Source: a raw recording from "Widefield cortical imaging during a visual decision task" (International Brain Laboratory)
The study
Head-fixed mice turn a wheel to report the side of a grating while the dorsal cortex is filmed by live widefield calcium imaging. The collection holds similar excerpts from several mice and days.

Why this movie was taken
It is one routine session excerpt, not chosen for what it shows, and may be uneventful. Left panel: raw fluorescence under 470 nm light. Right panel: change from the excerpt's own mean (mid-grey none, white +6%, black -6%), not corrected for blood flow, so brightness changes can mix calcium and blood signals. One contrast is used for the whole movie, set separately for each movie. 417 frames cover 0 to 40.0 s (about 0.1 s apart); no clock is visible in the two frames supplied. Scale, orientation, mouse line and calcium indicator are not given. Trials (onset, side, contrast; outcome): 2.1 s right 6.25%, error 2.3; 6.4 left 6.25%, reward 6.8; 10.7 left 6.25%, error 11.6; 15.8 left 0%, error 16.2; 20.0 left 25%, reward 20.5; 23.1 right 12.5%, reward 23.9; 26.7 left 100%, reward 27.0; 29.8 right 6.25%, error 30.1; 33.8 right 25%, reward 34.2; 37.1 right 12.5%, reward 37.5.

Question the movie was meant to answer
Does fluorescence across the dorsal cortex change over the excerpt, where and when, and is any change related to gratings, side, contrast or outcome?

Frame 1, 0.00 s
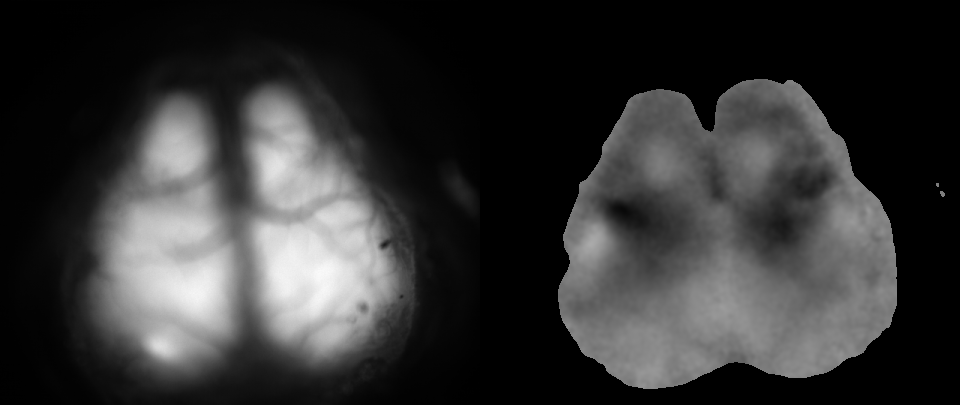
The dorsal cortex is seen here from above, its two hemispheres divided by the midline sinus and crossed by branching surface vessels that absorb light. The narrower end is probably frontal, which would place motor areas there, somatosensory cortex in the middle and visual cortex at the broad rear. When neurons fire, calcium enters through voltage-gated channels and the indicator brightens, so each patch sums many cell bodies and processes. Active tissue also draws in blood, whose haemoglobin absorbs light, and that is not corrected here. In other widefield studies a grating first excites visual cortex opposite its side, while wheel turning, licking and body movement engage much of the cortex on both sides. The ten trials probe whether such signals follow side, contrast or outcome.

About 2 s before the first grating, the cortex is already uneven. Central-lateral territory, probably somatosensory or sensorimotor, lies well below its excerpt mean in both hemispheres, while frontal patches and the posterior cortex stay near it. The rough symmetry suggests a shared state, perhaps less limb or face movement than later, though greater blood volume could also darken it. Low means low relative to these 40 s, not inhibited. One frame cannot separate these possibilities.

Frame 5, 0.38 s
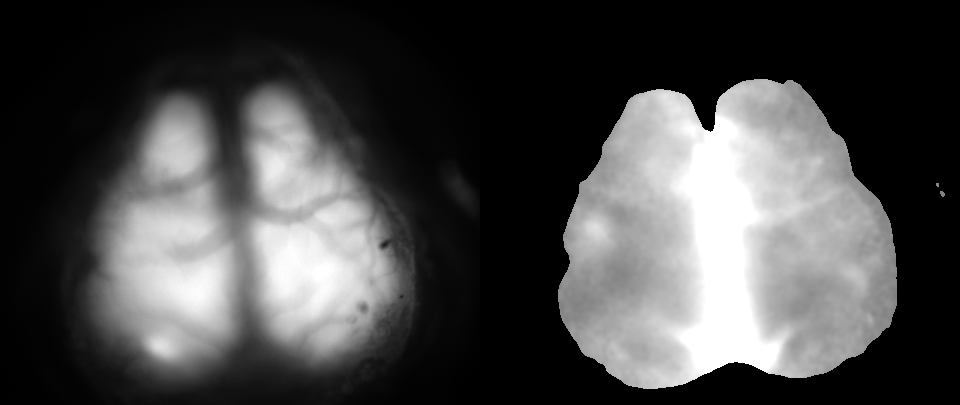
Blood in the brain's venous drainage probably makes this interval's most striking change, on top of a cortex-wide rise. A faint streak along the midline sinus appears from about 0.1 s, and then within a single frame the sinus jumps to about +20% at its front and +10% behind, flaring at its rear where it should meet the transverse sinuses, while a side vessel brightens weakly. Cortex on both sides gains about 4-6% in the same frame, and the blood-filled sinus is dark to begin with, so a shared gain in light looks larger there. The sinus still gains more light than its flanks. Neurons cannot fire inside a sinus; a breath, pulse or brace that empties it of dark blood would fit, with scattered fluorescence from medial cortex adding to it. The surface vessels do not shift sideways, so brain displacement finds little support, though a change of depth is not excluded.

The central-lateral low fades more gradually in both hemispheres, and most of the cortex then lies at or above its mean. This probably includes calcium recovery, as blood volume usually changes more slowly, but the final step is too widespread to assign. The first listed grating is 1.7 s away, so it cannot be the cause.

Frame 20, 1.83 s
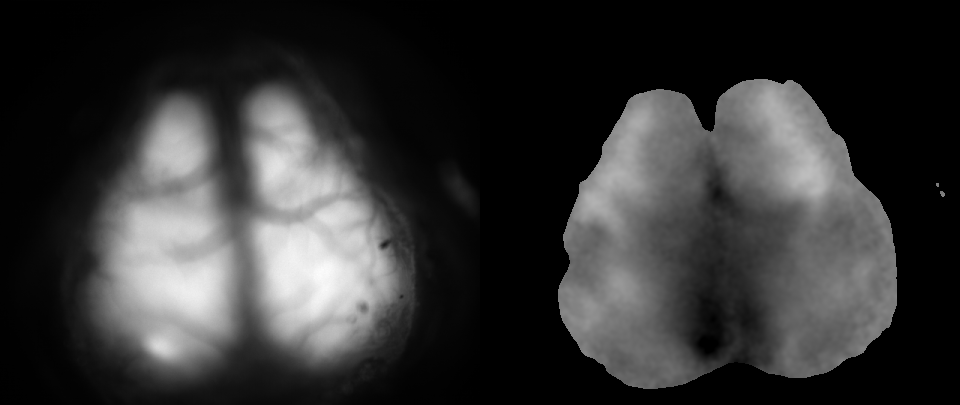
Sensorimotor cortex probably became active in both hemispheres around the sinus flash, perhaps as the mouse moved its forelimbs or face. Paired anterolateral patches pass about +6% between 0.67 and 1.1 s, more extensively in one hemisphere, and then decline, leaving a weaker rise at 1.83 s. Their symmetry and distance from the sinus favour neuronal calcium.

The sinus behaves differently. Its flash shrinks to a streak by 0.58 s, and by 0.67 s the frontal sinus and a joining surface vein are already dark. The sinus then flickers between dark and near its mean from one frame to the next while the patches change smoothly. That rhythm is too fast for activity-driven blood inflow and suggests a rapid pulsation with breathing, heartbeat or movement.

Medial cortex swings just as abruptly: near the posterior midline it is about +3% or near its mean at 1.63 s and down to about -5% at 1.83 s, deepest at the rear. A synchronised fall in medial calcium is plausible, but the low also covers the sinus, so venous blood may contribute.

All this precedes the 2.1 s grating. This task requires a still wheel for 0.4-0.7 s before each stimulus (PMC8137147), so the fading patches might reflect settling, but wheel movement is not shown.

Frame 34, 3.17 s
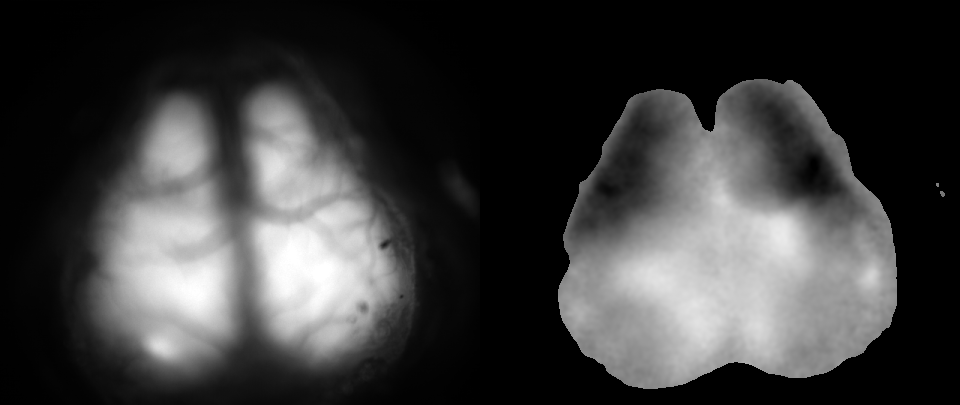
Sensorimotor cortex in one hemisphere probably responds during the first trial's wheel turn. Brightening there at 2.31 s, just after the 2.1 s grating and around the 2.3 s error, condenses by 2.50 s into a central patch that weakens but outlasts the choice. A forelimb movement or its sensory feedback would fit such a one-sided focus. Posterior visual cortex shows no distinct one-sided rise, as might be expected at 6.25% contrast, and the 0.2 s choice may have been prepared before the grating.

The medial low largely clears by 2.02 s, before the grating, and medial cortex is raised by 2.2 s. A swing of about 8% in under 0.4 s fits synchronised calcium better than blood inflow, though the midline brightening at 2.21 s includes the sinus.

After the error, anterolateral cortex darkens on both sides, slowly until 2.69 s, then steeply towards -6%. Falling calcium and delayed blood inflow may both contribute. The frontal sinus and a joining vein brighten at 2.98 s, another brief venous pulse. By 3.17 s that streak fades while central and medial-posterior cortex brightens bilaterally, possibly reflecting continued movement or arousal.

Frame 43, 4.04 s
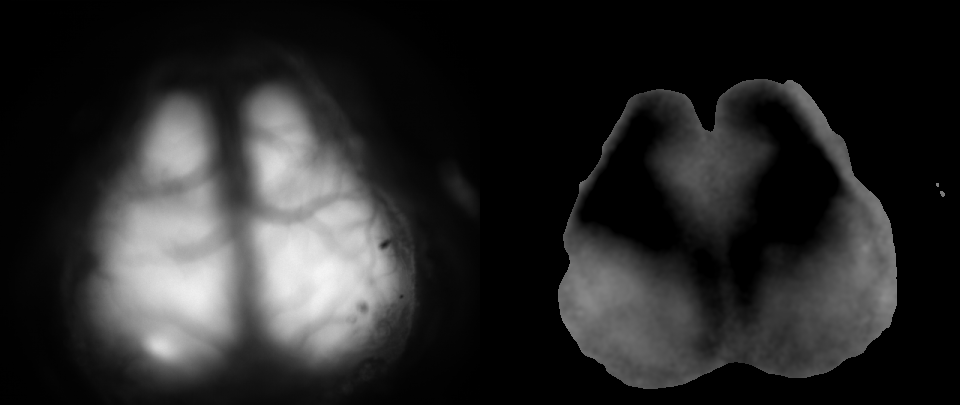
Retrosplenial cortex, or the medial visual areas beside it, probably became active on both sides about 1.2 s after the error and then fell quiet. The frontal sinus flares again at 3.27 s, suggesting another brief movement or pressure change. By 3.46 s, paired patches flank the posterior midline; they weaken but stay distinct until 3.85 s, outlasting the sinus flash and lying in tissue beside it, which favours calcium. Error noise, arousal or movement could have driven them; no new grating appears.

Sensorimotor cortex meanwhile sinks further. Its paired anterolateral lows expand from 3.65 s, and by 4.04 s they reach centrally and join a new low along the posterior midline where the patches had been. This last drop takes at most 0.2 s and is darker beside the sinus than over it, so falling calcium probably contributes strongly. Delayed blood inflow may deepen the slower frontal low. Lateral posterior cortex dims less. The mouse may be settling, but its behaviour is not shown.

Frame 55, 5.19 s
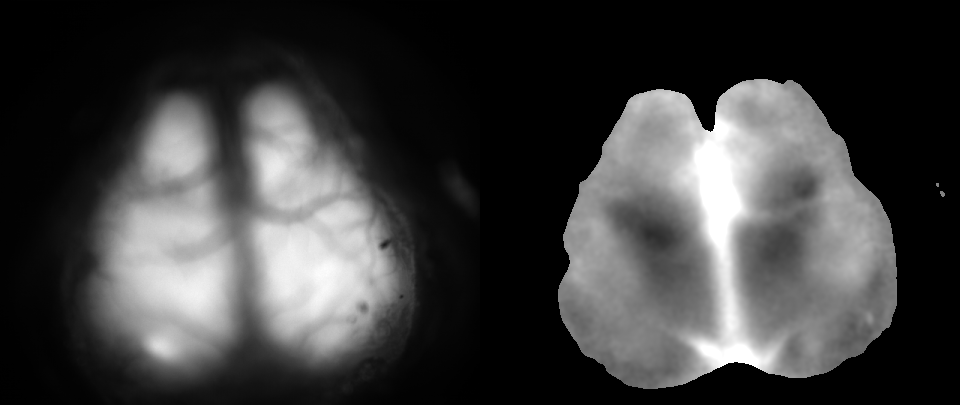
The cortex probably leaves its quiet state before the sinus moves again. Retrosplenial and nearby medial cortex first swing sharply on both sides: the posterior midline low mostly clears by 4.23 s, returns wider and deeper by 4.42 s, and mostly clears again by 4.62 s. Blood inflow rarely reverses so fast, so synchronised neurons falling silent and firing together are more likely, though movement could contribute.

The 4.62 s rise spans most cortex, with paired frontal patches and lateral patches, perhaps face or whisker somatosensory cortex. It comes before any sinus flash, favouring calcium linked to arousal or movement. No new grating is due until 6.4 s; in this task's standard design an error adds a 2 s interval (PMC8137147), which would end at about 4.3 s, a possible trigger. Central sensorimotor cortex recovers more slowly.

From 5.00 s the frontal sinus and joining veins brighten, and at 5.19 s the whole sinus exceeds +6%, its front reaching about +19% and its rear flaring as at 0.38 s. Through the preceding quiet state the frontal sinus changed smoothly, without its earlier flicker, so the pulsation seems to return with cortical activity. Bracing, or stronger breathing as the animal becomes active, could link them.

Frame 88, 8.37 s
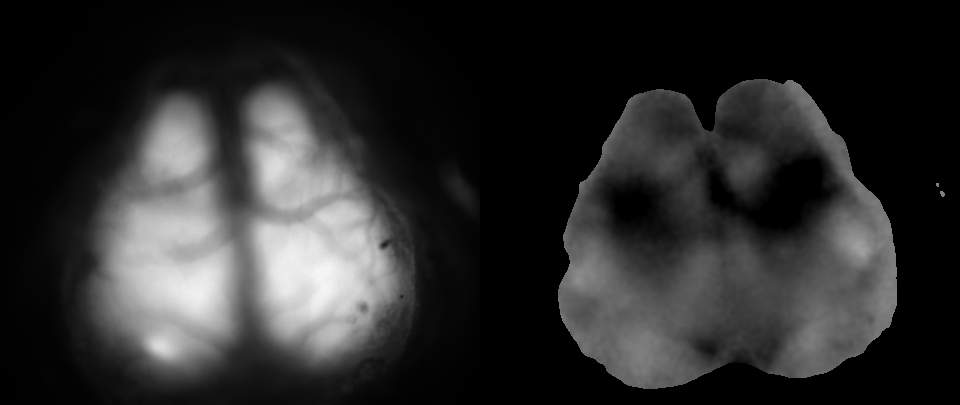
Sensorimotor cortex probably drives the second wheel turn. As after the first sinus flash, paired anterolateral patches brighten within 0.6 s, while the frontal sinus and joining vein flicker between dark and near their mean. The smooth tissue rise beside a flickering sinus favours calcium. Central patches join by 6.25 s, before the 6.4 s grating, so they may reflect posture or preparation.

By 6.73 s, just before reward, frontal and sensorimotor cortex surge on both sides, with a compact central focus in one hemisphere. It resembles the first trial's focus, and both choices were left reports, so the wheel turned the same way; a limb signal fits. Visual cortex shows no distinct one-sided response.

At 6.83 s, within 0.1 s of reward, paired retrosplenial patches dip by about 3%, recover by 7.0 s and dip again at 7.2-7.3 s, while frontolateral cortex stays bright, possibly with licking. The central focus is gone by 7.31 s. Sensorimotor cortex then falls to about -6% or below bilaterally by 8.37 s. The sinus and vein darken strongly by 7.88 s and the frontal sinus stays 7-9% low, implicating blood; the tissue lows keep deepening over the same 0.5 s, so falling calcium probably contributes, as after the error. The low is therefore not specific to errors.

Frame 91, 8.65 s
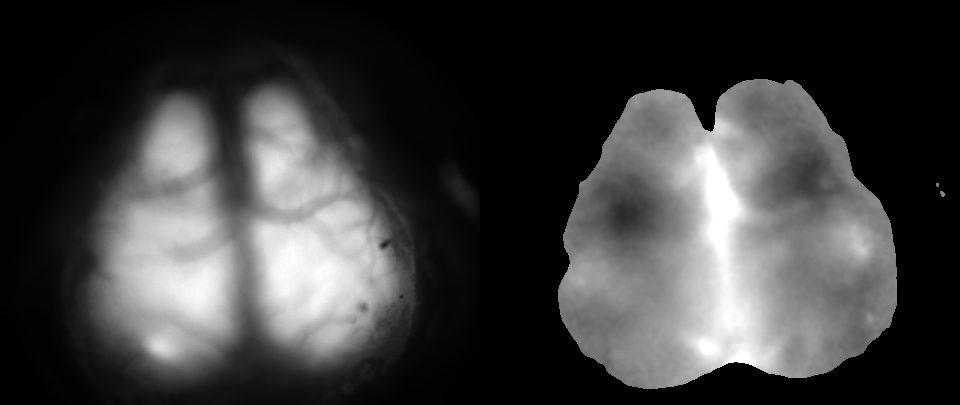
Retrosplenial and neighbouring medial cortex probably leaves the post-reward quiet state first. By 8.46 s paired lobes brighten beside the posterior midline, slightly stronger in the tissue than over the sinus between them, while the frontal sinus is still dark. That placement and order favour synchronised calcium entry, perhaps with arousal or a starting movement.

The sinus follows: its frontal part brightens at 8.56 s, and by 8.65 s it exceeds +6% along much of its length and flares at the rear, with the joining vein only weakly lifted. Going from deep low to flash within 0.3 s again suggests bracing, brain displacement or venous emptying, and its glare now hides medial calcium.

Sensorimotor lows shrink on both sides but persist, so that cortex recovers later, as after the error. This cortex-then-sinus sequence now follows a reward, 2 s before the next grating, which weakens my earlier idea that an error timeout's end triggers it.

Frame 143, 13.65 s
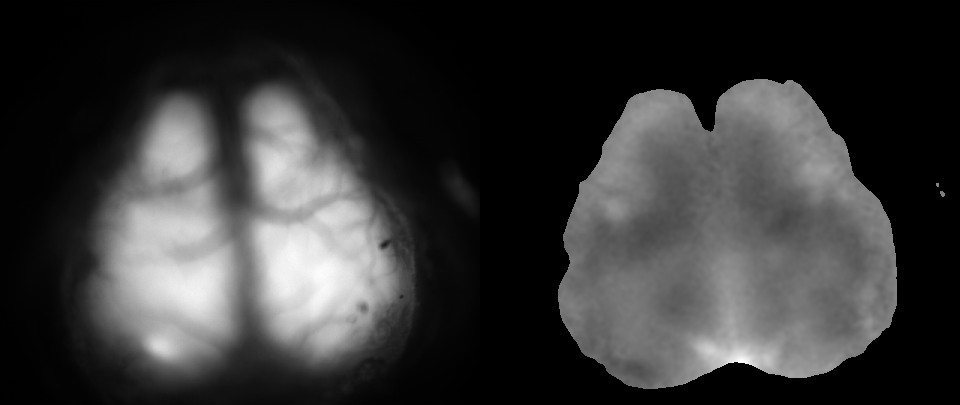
Sensorimotor cortex makes its strongest response so far between trials, probably during a vigorous spontaneous movement. A compact central focus starts in one hemisphere by 9.04 s, while the sinus is still bright, and by 9.62 s central patches exceed +6% on both sides, over 1 s before the 10.7 s grating. Their position in tissue favours calcium from limb movement or its feedback. A lopsided central focus therefore needs no grating or reported choice, which weakens my earlier link to left reports, though the wheel may still have moved. At 10.00 s most frontal and central cortex peaks for a single frame, and by 10.29 s weaker paired patches remain.

Retrosplenial and medial cortex dips sharply on both sides at 10.58-10.67 s, before the grating, and again, deeper, at 11.35-11.44 s, before the error. Each low clears within about 0.2 s, favouring synchronised calcium loss unrelated to outcome. The 6.25% grating evokes no clear visual response: one lateral-posterior border is slightly bright at 11.15 s, but both hemispheres rise by similar amounts.

After the 11.6 s error, most cortex sits near its mean at 12.02 s. The whole sinus flashes in single frames at 12.40 and 12.60 s, then anterolateral cortex brightens mainly in the other hemisphere at 12.79 s, perhaps with face or forelimb movement. Medial cortex dips once more at 13.37 s, and by 13.65 s medial frontal and central cortex are moderately low.

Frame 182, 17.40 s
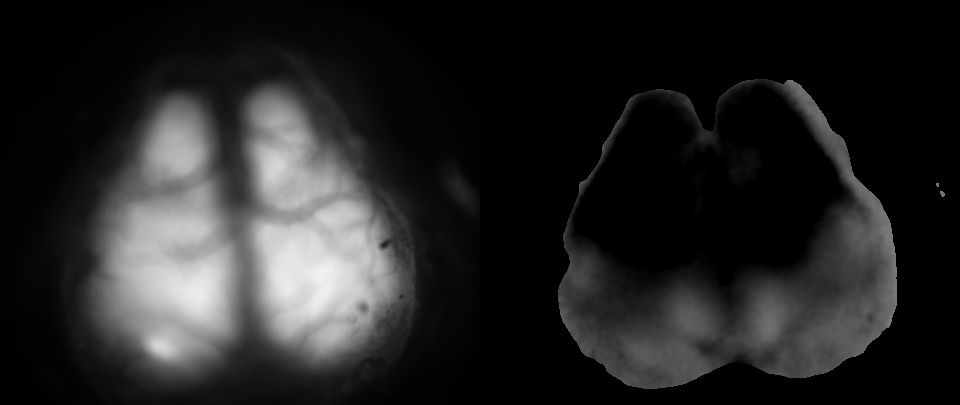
Frontal and sensorimotor cortex probably shifts from movement-related activity into its deepest quiet state so far. A central patch brightens in one hemisphere from 14.42 s, and the whole sinus flashes at 14.81-15.00 s, again suggesting bracing or a breathing-linked pulse. By 15.58 s, before the 15.8 s trial, anterolateral cortex surges on both sides, unequally, while the frontal sinus flickers. Frontal-anterolateral activity is still present at 16.15 s; at 0% contrast no grating can drive it, so preparation or movement is likelier. A posterior-lateral area in the other hemisphere falls by about 3% between 15.8 and 16.2 s without a partner and stays low until about 16.6 s, so posterior cortex can become one-sided with no grating at all.

After the 16.2 s error, most cortex is near its mean at 16.73 s, then falls below -6% across both frontal and central regions by 17.40 s. The drop covers tissue without following vessels, favouring falling calcium, probably deepened by delayed blood inflow; the frontal sinus also darkens steadily, its flicker gone. Medial-posterior patches, probably retrosplenial or medial visual cortex, are spared but still below their mean. Similar lows followed an earlier error and reward by 1-2 s, so settling after movement may explain them better than outcome.

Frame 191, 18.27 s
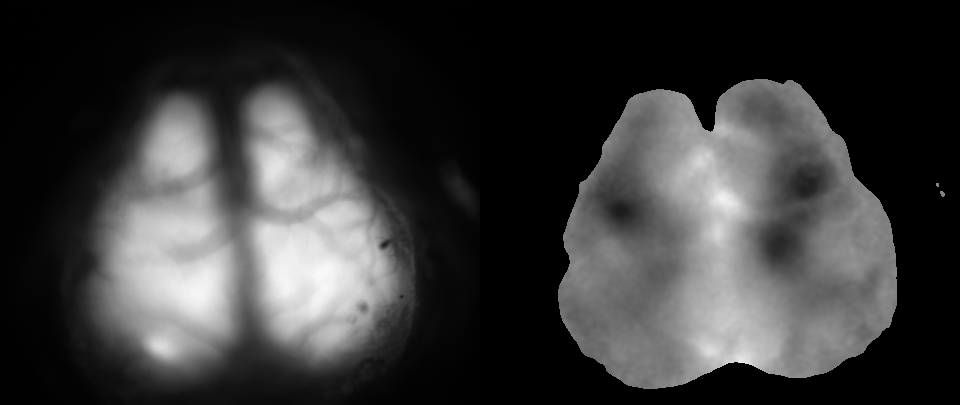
Medial frontal cortex, probably secondary motor cortex, leads the exit from the quiet state this time. Frontal and central cortex stays below −6% through 17.69 s. By 17.88 s paired medial frontal patches begin to lift while the medial-posterior patches, spared until now, dip, much like the posterior dip that preceded the 4.62 s rise. Within the next 0.1 s most cortex climbs towards its mean on both sides. That is too fast for blood volume alone, and the frontal sinus is still darker than its flanks at 18.08 s, so neurons firing together again, with arousal or a starting movement, are the likelier cause.

Anterolateral and central sensorimotor foci lag, shrinking to one low in one hemisphere and two in the other by 18.27 s. Only then do the frontal sinus and posterior medial strip brighten, again cortex before sinus. The next grating is 1.7 s away, so it cannot be the trigger.

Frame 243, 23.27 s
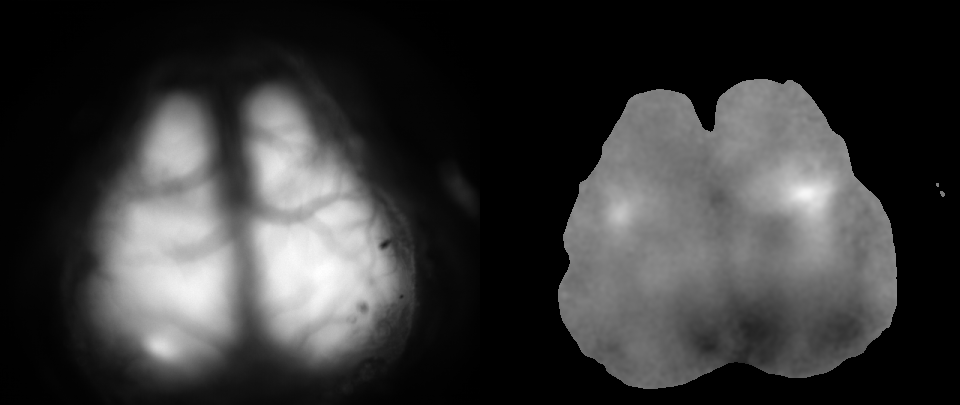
Visual cortex probably gives its first recognisable grating response here. After the left 25% grating at 20.0 s, a posterior-lateral patch brightens in one hemisphere from about 20.3 s, before the 20.5 s reward, peaks near +5% at 20.77 s while its partner reaches 1.6%, and is gone by 21.73 s. Reward therefore cannot have started it. The earlier 6.25% gratings evoked nothing this distinct, so contrast may matter. In other sessions of this mouse, right 100% gratings favour the opposite posterior patch, so this is the hemisphere opposite the left grating. The 0.3 s delay is long for a first visual volley, which begins within about 0.05 s in similar tasks (PMC8324299), so the turn or the moving grating may add to it.

Sensorimotor cortex again acts independently of gratings: at 19.13 s both sides surge, most strongly in the other hemisphere, probably with spontaneous movement. After reward, bilateral frontolateral activity fades, medial cortex dips briefly at 21.35 s, and paired lows deepen until 22.21 s. The whole sinus then flashes by 22.50 s.

Unequal sensorimotor foci return by 23.08 s, at or just before the right grating, so they probably reflect movement or preparation. Posterior cortex is low from 22.98 s in one hemisphere and more widely by 23.27 s, which could mask a weak visual response.

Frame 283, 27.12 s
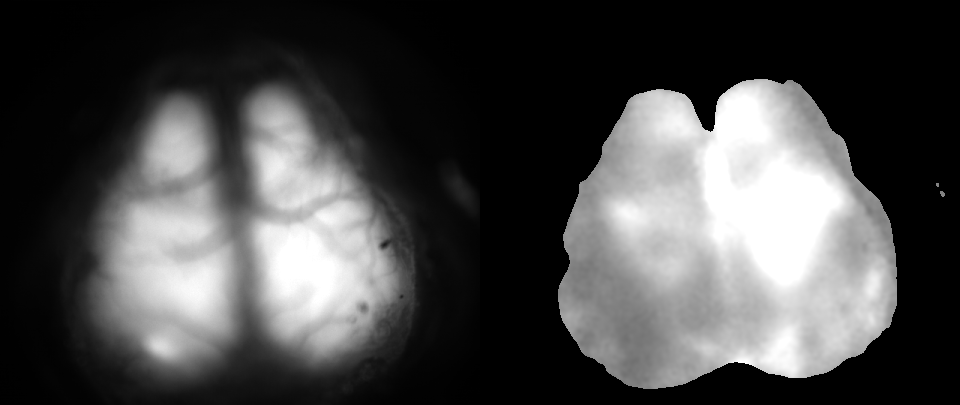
Visual and sensorimotor cortex in one hemisphere probably respond together to the strongest grating. A posterior patch and a lateral patch brighten without equal partners from 26.83 s, 0.1 s after the left 100% onset and before the 27.0 s reward, and the posterior patch reaches about 3.6% by 27.12 s while its partner stays flat. It lies in the hemisphere opposite the grating, as after the left 25% grating, and comes faster. This supports my 25% reading, though movement could recruit these areas too.

The same hemisphere's sensorimotor cortex far exceeds +6%. The bright frontal sinus contributes glare, but the focus extends well behind the joining vein, favouring calcium from limb movement. The right report at 23.9 s also came with a strong focus here, above +6% at 23.37-23.65 s, but it lay anterolaterally, while central cortex stayed equal on the two sides. The central part may therefore be what follows left turns, though contrast also differs. Frontal cortex was then bright while paired retrosplenial patches dipped beside a brighter sinus at 23.94 s and more sharply at 24.42 s, probably falling calcium.

Between trials, sensorimotor cortex again sinks bilaterally (25.19 s) and partly recovers as the whole sinus flashes (25.58 s). Unequal anterolateral foci return by 26.44 s, before the grating, so the similar foci at 23.27 s need no visual trigger.

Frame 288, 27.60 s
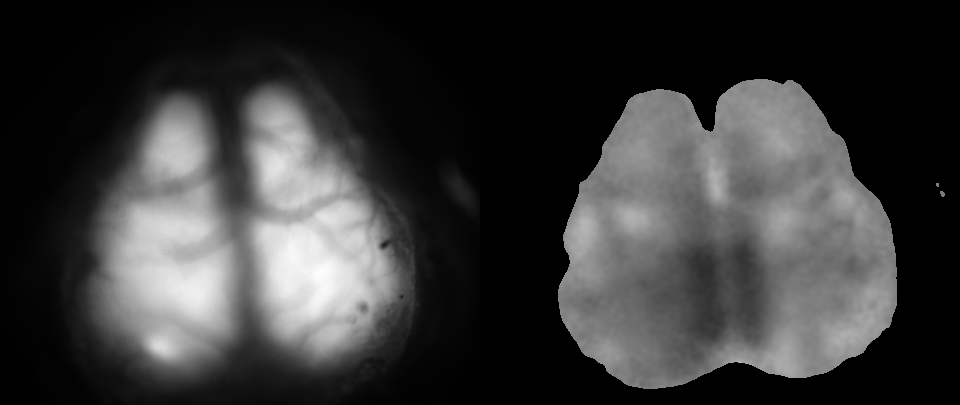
Sensorimotor cortex probably ends its response to the left turn here, and retrosplenial cortex then falls quiet. The strong one-sided focus persists at 27.21 s, shrinks by 27.31 s and is mostly gone by 27.40 s, while the frontal sinus stays bright until 27.50 s. This separation argues that sinus glare did not make the focus and favours calcium, though a drop this steep, shared by most cortex, may include movement or blood signals. The posterior visual patch fades over the same frames, so a grating response still cannot be separated from turn-related activity.

Paired retrosplenial strips then darken by 27.40 s, reach about −6% at 27.50 s and partly recover by 27.60 s. They lie in tissue on both sides of a less dark sinus, and this rapid reversal favours neurons briefly falling silent together over blood inflow. Posterior medial dips also followed the rewards at 6.8 and 23.9 s, so reward or licking may contribute, but the dips at 4.42 and 17.88 s show that reward is not required.

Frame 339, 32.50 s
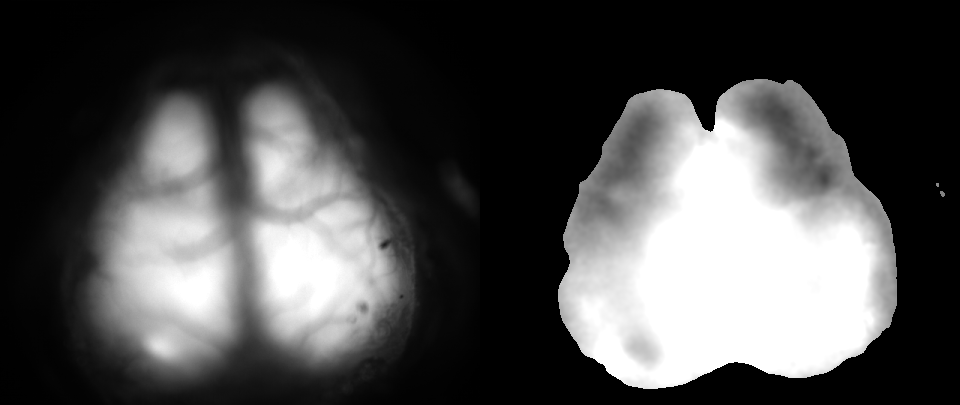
Medial, central and posterior cortex probably swings from a deep quiet state into the largest synchronised activation so far. Sensorimotor cortex first sinks bilaterally by 28.46 s. Paired retrosplenial lobes brighten from 28.75 s beside a still-dark frontal sinus, and the sinus flashes only at 29.13-29.23 s, again cortex first. Around the 30.1 s error, frontal and sensorimotor cortex is modestly raised without a distinct visual response. A central focus in the same hemisphere as at 27.12 s grows to about +5% by 30.19 s; this was a left report, so it supports the left-turn link.

From 31.44 s, 1.3 s after the error, sensorimotor cortex forms a bilateral low joined across the midline, sparing medial frontal and lateral patches. It is shallower than at 17.8 s. Medial and posterior tissue rises from about 32.1 s while the frontal sinus stays dark, and passes about +5% by 32.40 s. At 32.50 s most cortex behind the frontal lobes exceeds +6% for a single frame as the sinus also flashes, while anterolateral cortex stays lower. The ordered rise beside a dark sinus favours calcium, with a brief venous or scattered-light pulse added at its peak. Arousal, movement or a spontaneous synchronous discharge could explain it; the next grating is 1.3 s away.

